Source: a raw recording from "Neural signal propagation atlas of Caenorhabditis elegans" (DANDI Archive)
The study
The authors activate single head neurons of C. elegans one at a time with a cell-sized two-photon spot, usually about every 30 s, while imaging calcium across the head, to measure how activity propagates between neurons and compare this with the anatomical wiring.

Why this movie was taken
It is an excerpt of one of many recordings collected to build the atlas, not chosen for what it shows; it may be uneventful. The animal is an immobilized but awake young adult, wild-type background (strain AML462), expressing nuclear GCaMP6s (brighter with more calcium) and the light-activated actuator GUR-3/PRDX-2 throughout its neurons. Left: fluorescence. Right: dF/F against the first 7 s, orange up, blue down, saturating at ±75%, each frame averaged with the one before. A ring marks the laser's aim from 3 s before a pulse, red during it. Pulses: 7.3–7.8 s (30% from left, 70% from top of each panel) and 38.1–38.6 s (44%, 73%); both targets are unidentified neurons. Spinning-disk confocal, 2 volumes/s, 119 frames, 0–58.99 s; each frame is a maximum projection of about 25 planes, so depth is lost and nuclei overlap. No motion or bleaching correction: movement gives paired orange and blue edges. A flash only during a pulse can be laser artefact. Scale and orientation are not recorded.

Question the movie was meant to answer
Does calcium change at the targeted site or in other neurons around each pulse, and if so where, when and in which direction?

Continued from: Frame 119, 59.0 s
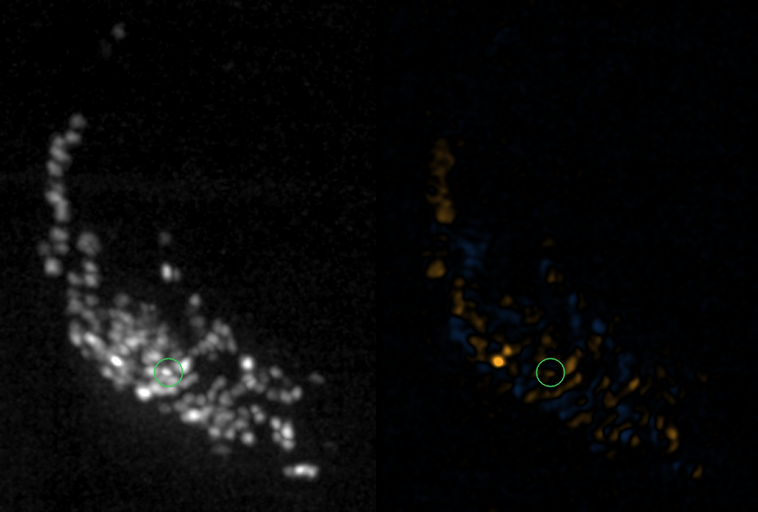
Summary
C. elegans neurons mostly signal with graded voltage. Light on GUR-3/PRDX-2 should depolarize a neuron and admit calcium, which nuclear GCaMP6s reports with delay. Before the first pulse the ganglia were near baseline. Most of the flash at 7.5 s was directly excited fluorescence, but a dim neuron beside the target kept a rise of about 50% from the first volume after the light, held it to about 18 s and lost it by 30 s. A group deeper in the ganglia emerged around 11–11.5 s, peaked at 15–19 s and was mostly recovered by 30.5 s. The presumed target began with a small rise after the pulse, climbed to the display's limit by about 27 s and stayed there to 59.0 s. Its edge and cord-side neighbours rose later; the edge neighbour levelled off by 26 s, and both declined during the last 15 s. One more neuron rose briefly at 24–30 s. The second pulse gave a flash at 38.5 s and no clear response; its target was about 20% brighter from 48 s, within the range of slow drift elsewhere. The cord's brief swings were probably tissue movement.

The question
The movie answers this partly. After the first pulse, calcium very probably rose at the targeted site and nearby: first in a dim neuron beside the target (8.5 s) and weakly in the target, then in the deeper group (11–16.5 s), then strongly in the target and its other neighbours (16.5–38.0 s), with the target still high at 59.0 s. After the second pulse, neither the target nor any other neuron showed a convincing change (39.5, 47.0 and 59.0 s), although a small late rise at the target cannot be excluded. No inhibition is demonstrated: weak falls lie beside weak rises, and a 10% fall at the second target's outer side, immediate with the light, is more likely bleaching. Cause remains open. The order would allow relay from the target site to the group, but with one pulse per site, unidentified cells and the actuator in every neuron, it cannot be separated from direct activation of neighbours or spontaneous activity.

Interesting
First, the presumed target stays at about double its baseline or more for over 30 s after a half-second pulse. Its membrane may have a self-sustaining depolarized state, as RMD neurons can (PMC6401061), or peroxide may linger. I am confident of the persistence, not its cause, and clipping hides its true time course. Repeating the pulse in worms lacking GUR-3/PRDX-2, and in worms with impaired voltage-gated calcium channels, would test both.

Second, the dim neuron beside the target responds at once, about 3 s before the deeper group. It also flashed in the pulse, so it may have been activated directly and may be the group's driver as readily as the target. The order is fairly secure, the explanation is not. Repeated pulses, aim offsets and mutants defective in synaptic or peptide release would help, with NeuroPAL identification.

Third, the edge neighbour falls to about half its peak between 42 and 59 s, at both phases of the cord's swing, while the target stays high. Calcium is therefore probably being controlled separately in adjacent cells. Whether the second pulse hastened the decline is unknown. Tracking nuclei in three dimensions with a calcium-insensitive reference, with and without a second pulse, would decide.

